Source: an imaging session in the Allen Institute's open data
# Held down by vision, roused by running: VIP cells in the upper layers of one mouse's visual cortex

In this mouse, the VIP interneurons of primary visual cortex spent most of an hour of visual stimulation being held down. While the animal sat still, an empty grey screen left them more active than gratings of any contrast. Running changed the rule: faint gratings now excited the cells, and only strong ones suppressed them. That suppression appeared to have a short, specific memory. If a strong grating had the same orientation as the one before it, it suppressed the population only about half as much.

A few cells stood apart. Seven of the deeper cells stayed active through runs and ignored the faint gratings that drove their neighbours. Near the surface, one cell did the opposite: it fell quiet during runs and took most of a minute to recover.

## The circuit and the experiment

VIP cells are inhibitory neurons named for a peptide they make, vasoactive intestinal peptide. Other work shows that they mainly inhibit somatostatin (SST) interneurons, which inhibit excitatory pyramidal cells and also inhibit the VIP cells in return. Active VIP cells can therefore lift inhibition from the local circuit. Running is known to recruit them. Large, high-contrast gratings drive SST cells and suppress VIP cells, while faint gratings favour VIP cells (Millman and colleagues, eLife, 2020). Only VIP cells were recorded here, so every statement below about their partners is an inference.

The mouse was a six-month-old male whose VIP cells made the calcium indicator GCaMP6f. It was head-fixed on a disc, free to run, and had no task. It ran 27% of the time, typically at 15 cm/s. Gratings drifted in one of eight directions for two seconds, separated by one second of grey. In two blocks they drifted at one cycle per second (1 Hz) and their contrast varied from 5% to 80%. In two others contrast stayed at 80% while the drift rate varied from 1 to 15 Hz. Of the 1,120 trials, 28 were left blank, and six minutes of grey divided the session in half. Here "faint" means 5–20% contrast and "strong" means 80%.

A two-photon microscope sampled eight planes, each 400 µm across, 9.5 times a second. The images were dim, and 67 distinct cells gave clear signals, at depths from 64 to 316 µm. Activity is given in units of each cell's own standard deviation (SD) over the session. Noise keeps even a silent cell a little above zero, so differences mean more than ratios. A response is the change from just before a grating.

## At rest, gratings keep the cells below their level on grey

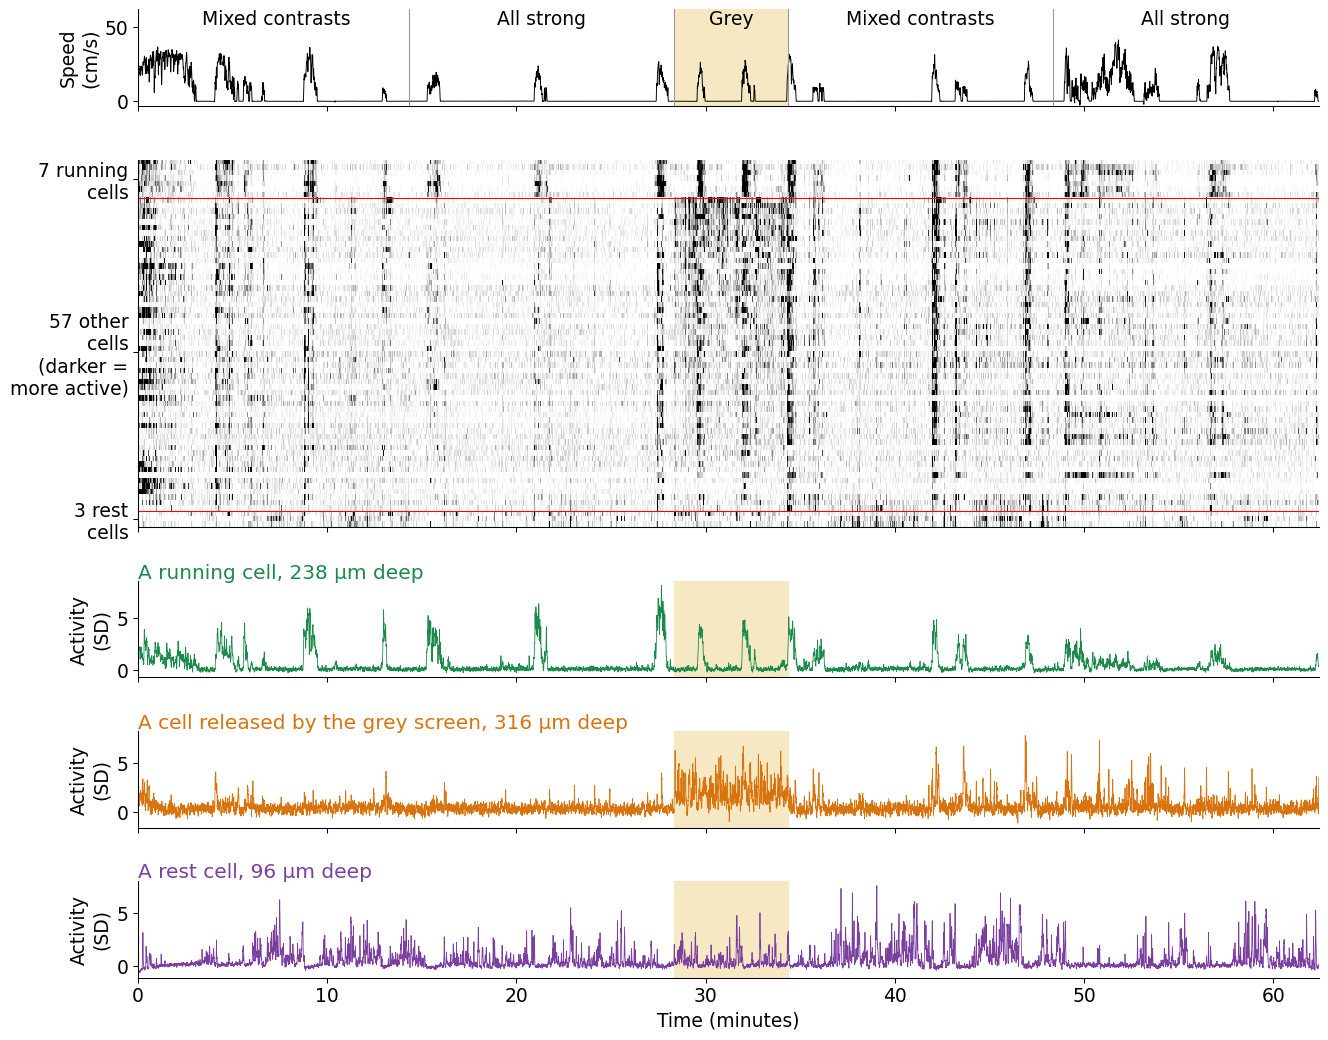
The figure shows the whole hour: running speed, all 67 cells, and three cells with very different habits. The shaded band is the long grey screen.

When the gratings stopped, the population rose within seconds and stayed up for all six minutes. With the mouse still, mean activity was 0.83 SD on grey and 0.40 SD in the neighbouring stretches of gratings. Fifty-six of the 67 cells were more active on grey than both before and after it, and nine gained more than 1 SD. The effect of vision was as large as that of behaviour: sitting in front of grey gave about as much activity as running through a block of strong gratings (0.78 SD).

Blank trials showed how the release unfolds. When a grating failed to appear, the resting population climbed steadily from 0.43 to 0.87 SD, until the next grating cut the climb short four seconds after the last one ended. VIP cells are known to ramp up when an expected image is omitted (Garrett and colleagues, eLife, 2020), and such ramps can look like expectation or surprise. Here the ramp went about as high as the level the cells held during minutes of grey, so recovery from inhibition could be enough to explain it. The cells probably have a steady drive of their own, which the one-second gaps are too short to uncover.

## Running turns faint gratings into excitation

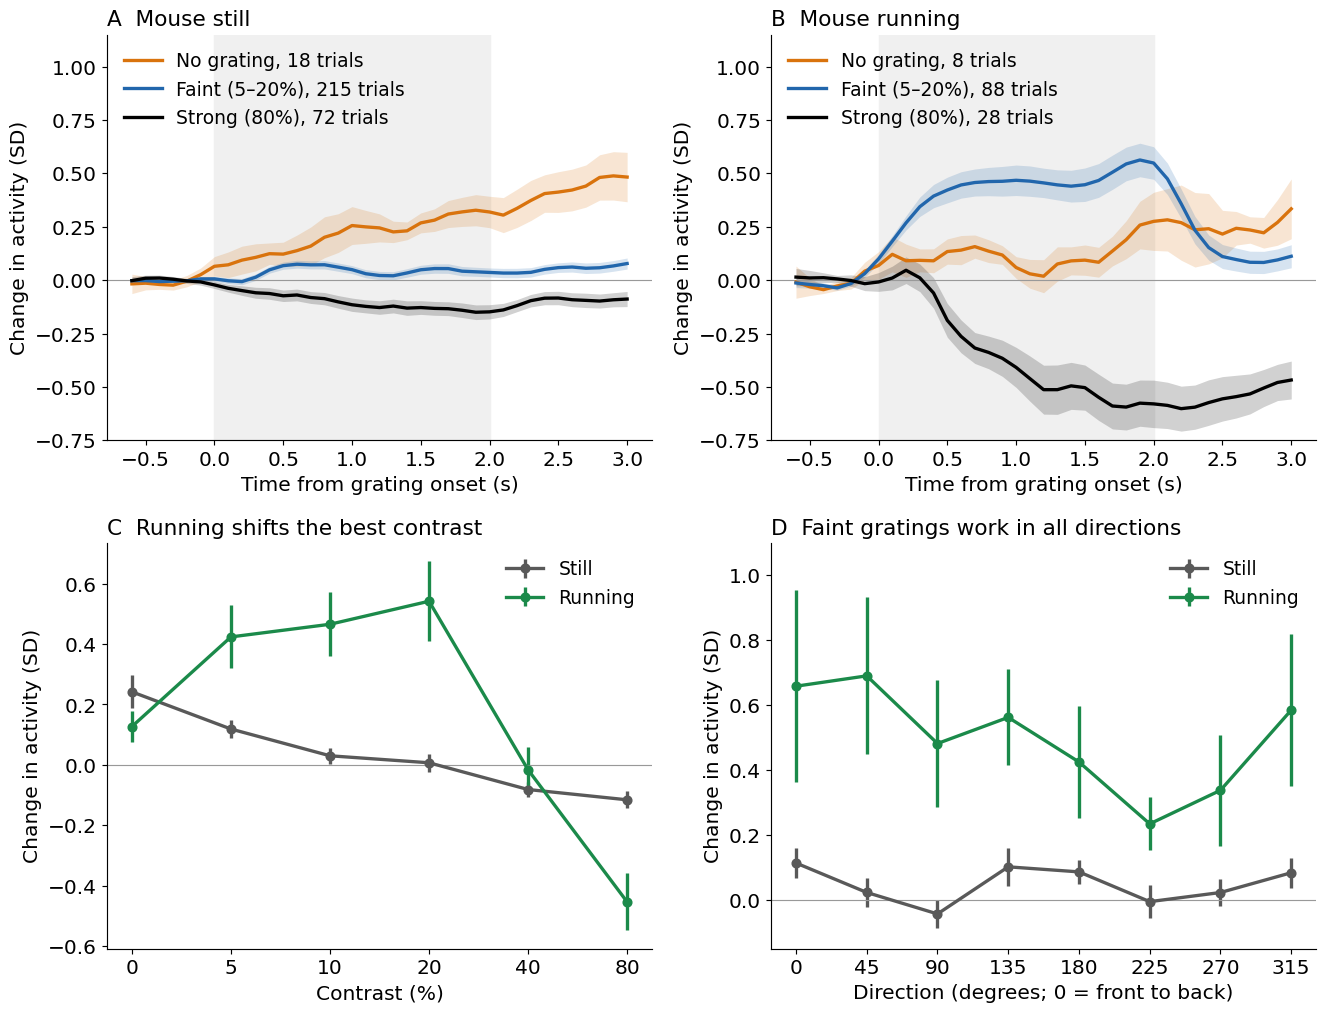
Panels A and B show the population's response with the mouse still and running; grey shading marks the grating, and bands and bars are standard errors. Strong gratings suppressed 50 of the 67 cells, as expected. The effect of faint gratings depended on what the mouse was doing.

At rest, every step up in contrast lowered the response (panel C). Faint gratings raised activity by 0.05 SD, less than the 0.24 SD gained when nothing appeared. During running they raised it by 0.48 SD, against 0.13 SD on blanks. They significantly excited 41 cells during running and only a handful at rest. The sharpest difference came at 20% contrast, which gave 0.01 SD at rest and 0.54 SD during running. The running response then fell to zero at 40% and to −0.45 SD at 80%.

Only eight blanks fell during running, but the end of each grating gives separate evidence of real excitation. When a faint grating vanished, activity in the running mouse dropped by 0.42 SD within a second. At rest it did not drop. The mouse did not change its speed appreciably with contrast.

The likely mechanism is a contest between excitation from local pyramidal cells and inhibition from SST cells. Running would bring VIP cells close enough to threshold for weak visual excitation to win, until rising contrast recruits enough SST activity to overturn it.

One expected feature was weak at best. Millman and colleagues, using the same mouse line, found that virtually all VIP cells preferred faint motion at or near the front-to-back direction, taken here to be 0 degrees as in their study. In this mouse faint gratings worked in every direction during running (panel D). The three directions within 45 degrees of front-to-back gave 0.65 SD and the other five 0.40 SD, a lean the expected way that fell just short of significance. Twenty-one cells distinguished directions, where chance would give about one, but only about a third of them preferred one of those three. The near-unanimous preference was absent, perhaps because this patch of cortex viewed a different part of the visual field.

## A repeated orientation suppresses less

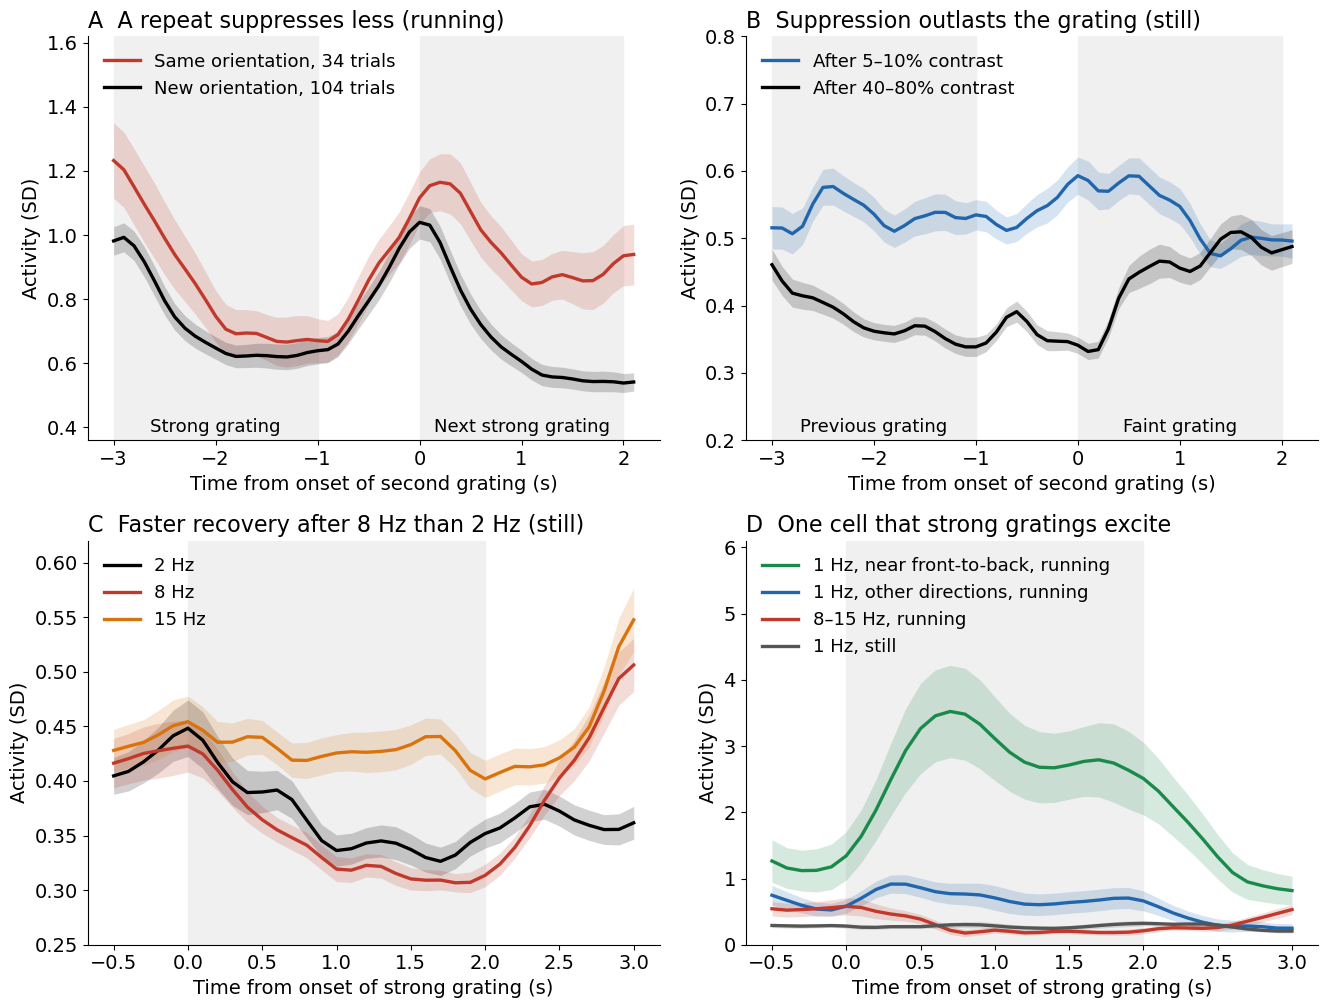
Panel A shows the most unexpected result. During running, the population rebounded in each gap between strong gratings. A grating of a new orientation then pushed it down from 0.93 to 0.59 SD (104 trials). When the orientation matched that of the previous grating, it went only from 0.98 to 0.90 SD (34 trials). None of more than a thousand shifted versions of the trial order produced so large a difference. Suppression was roughly halved, not abolished: measured from the top of the rebound, activity fell by 0.26 SD for a repeat and 0.45 SD for a new orientation.

The memory seemed narrowly tuned. Turning the grating by 45, 90 or 135 degrees gave much the same full response, −0.29 to −0.35 SD. An exact repeat of direction gave no net change, and the same stripes moving the opposite way lay in between, at −0.15 SD. The effect survived a change of drift rate and appeared in both halves of the session, and running speed was the same on both kinds of trial. Fifty-seven cells leaned the same way, and none significantly the other way. The grating two trials back left no trace.

A plausible cause is adaptation in orientation-tuned excitatory cells, or at their synapses onto SST cells. A repeat would call on the same tired inputs and recruit less inhibition, whereas a new orientation would call on fresh ones. This is the reverse of a simple novelty signal, since these VIP cells were more active for the repeat than for the change.

The finding was not predicted and needs a second animal. It came mostly from the first 20 seconds of runs, when repeats and new orientations differed by 0.40 SD, against 0.08 SD later. Seven running repeats among the 40–80% gratings of the mixed-contrast blocks did not show it. Nor was it detectable at rest, when the cells had little activity left to lose.

## At rest, slow gratings leave a longer shadow than fast ones

Suppression also outlasted the grating itself (panel B above). In the resting mouse, one second after a 40–80% grating, activity stood at 0.33 SD, compared with 0.59 SD after a 5–10% grating. The difference persisted into the next faint grating and closed about two seconds after the stronger one had ended.

Recovery depended on drift rate (panel C). Gratings at 2 Hz and 8 Hz pushed the resting population to almost the same level, 0.34 and 0.31 SD. Late in the gap it had rebounded to 0.45 SD after 8 Hz, but had reached only 0.36 SD after 2 Hz. Gratings at 15 Hz caused hardly any dip, though activity stayed well below its level on the long grey screen. During running only the extremes differed: the population recovered by 0.11 SD after 1 Hz and 0.41 SD after 15 Hz, but by about 0.3 SD after both 2 and 8 Hz.

A slow indicator cannot explain two different recoveries from the same level. One guess is that slow gratings leave a stronger after-image or offset response in the visual pathway, which keeps SST cells active through the gap. Whatever the cause, the grey between gratings was not a neutral baseline for these cells.

## A few cells broke the contrast rule

Strong 1 Hz gratings suppressed 42 cells and excited three. The most striking of the three lay 96 µm deep (panel D above). It rose by 0.72 SD on average when the grating drifted slowly and the mouse ran. It ignored the same grating at rest (−0.01 SD), and during running it was suppressed by gratings at 8–15 Hz (−0.36 SD). The excitation was present in three of the four blocks.

Direction mattered too. Slow motion within 45 degrees of front-to-back raised the cell by 1.8 SD (24 running trials), and the other five directions by an average of 0.1 SD (44 trials), although one of those also drove it. The other two excited cells leaned the same way.

This cell therefore responded best to locomotion combined with slow motion in roughly the direction that running itself would produce. It may receive unusually strong excitation from neurons tuned to such motion, enough to beat the inhibition that suppresses its neighbours once running adds its own drive.

## Most cells mark the start of a run, especially after a long pause

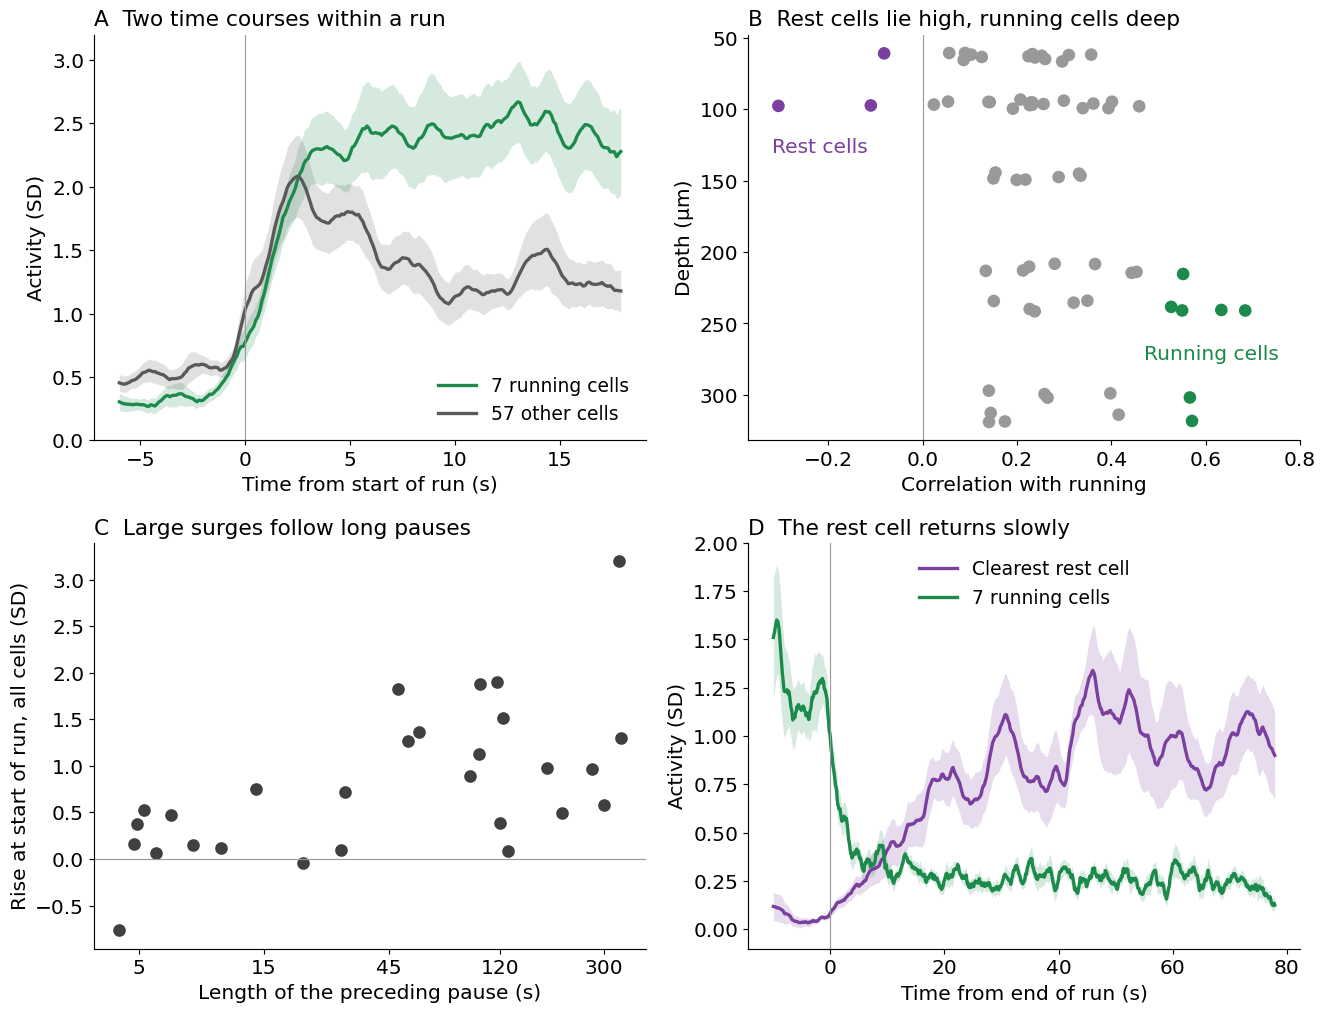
Running raised activity in 58 of the 67 cells, but within a run they followed speed only weakly. Panel A separates the seven cells most closely tied to running from the main group of 57, leaving aside three that preferred rest. Across 15 sustained runs, the main group peaked about 2.5 seconds after the start. Its rise averaged 1.30 SD over seconds 1–5 and shrank to 0.76 SD over seconds 12–18, even as the mouse sped up from 13 to 18 cm/s.

The surge depended on how long the mouse had been sitting (panel C). Twelve starts after pauses shorter than 45 seconds raised the population by 0.22 SD. Sixteen starts after longer pauses raised it by 1.23 SD. Runs after long pauses were faster, but about half of the difference remained once speed and the contrast on the screen were allowed for.

These cells thus seem to report a change of state as well as movement itself. In mouse cortex, noradrenaline-releasing axons become active around the start of walking and then fade, while acetylcholine-releasing axons stay active throughout (Reimer and colleagues, Nature Communications, 2016). A brief arousal signal of the first kind would fit the surge. After a short pause the mouse may still be aroused, leaving little change to report. No pupil measurement was available to test this.

## Seven deeper cells follow running and ignore faint gratings

Seven cells, picked for their close tie to running, stayed high while the others faded. Their rise was 1.72 SD early in a run and 2.15 SD later, and they were nearly silent at rest. Their correlations with running were 0.53–0.68, against a median of 0.23 for the remaining cells, though they signalled whether the mouse ran far better than how fast. All seven lay among the 27 cells deeper than 200 µm, and none among the 40 shallower ones (panel B).

They also treated vision differently. During running, faint gratings raised them by only 0.06 SD, against 0.54 SD in the main group. The long grey screen barely released them (0.12 SD). Yet strong gratings suppressed all seven, by 0.84 SD on average, about twice the drop in the main group but from a much higher starting level. Even a repeated orientation still lowered them by 0.59 SD. Picking cells for their link to running could favour visually unresponsive ones. However, the seven cells best tied to running in the all-strong blocks alone included six of these, and they too ignored faint gratings in the other blocks.

Visual excitation and visual suppression can therefore come apart in VIP cells. These seven appear to share the common inhibition while receiving little visual excitation, and to depend on a sustained input during movement, plausibly acetylcholine. They may be the end of a continuum and not a separate type. The other 20 deep cells responded to faint gratings as strongly as shallow ones, and even these seven lost about half their activity in runs lasting beyond 40 seconds.

## A superficial cell waits for the mouse to settle

Three cells were less active during running, all within 100 µm of the surface. Two were weak cases. The third, the brightest of the 67, was unmistakable. It produced 6.3 large calcium events per minute at rest and 0.8 per minute once a run was five seconds old, although it often fired as the run began.

Its return was slow (panel D). Activity averaged 0.19 SD in the first five seconds after a stop, 0.63 SD at 10–20 seconds and 1.12 SD at 40–80 seconds. It rose in all 13 long pauses, whereas the running cells switched off within seconds. Strong gratings suppressed it as they did most VIP cells, but the long grey screen did not release it, and it was most active in the mixed-contrast blocks.

Bugeon and colleagues (Nature, 2022) found that VIP types in visual cortex are more active during running, except for a putative layer 1 type marked by the gene reelin, which does the opposite. This cell's depth and behaviour fit that type, though its identity is a guess. Its slow return suggests that it follows the fading of arousal, perhaps as inhibition through muscarinic acetylcholine receptors wears off.

## How far these results reach

Brain movement is an unlikely source of the running signals. At the start of runs the brighter cells gained a median 45% in fluorescence, while bright, inactive spots lost a few percent. Six cells visible in two planes brightened in both, and each was counted once. The surrounding tissue showed similar signals at about a fifth of the size, and these were subtracted.

The focus did drift during the hour, enough to change many cells' resting brightness more than twofold. Comparisons between interleaved trials are safe from this, but slow change or learning cannot be judged. Quiet VIP cells would have been missed, so the fractions describe active cells in one mouse. Running cannot be separated from the arousal that accompanies it, and eye movements, which drifting gratings can provoke, were not measured.

Within those limits, the session suggests when VIP cells are best placed to lift inhibition from the cortex: as the animal rouses itself after a long pause, and when it runs with little contrast in view.

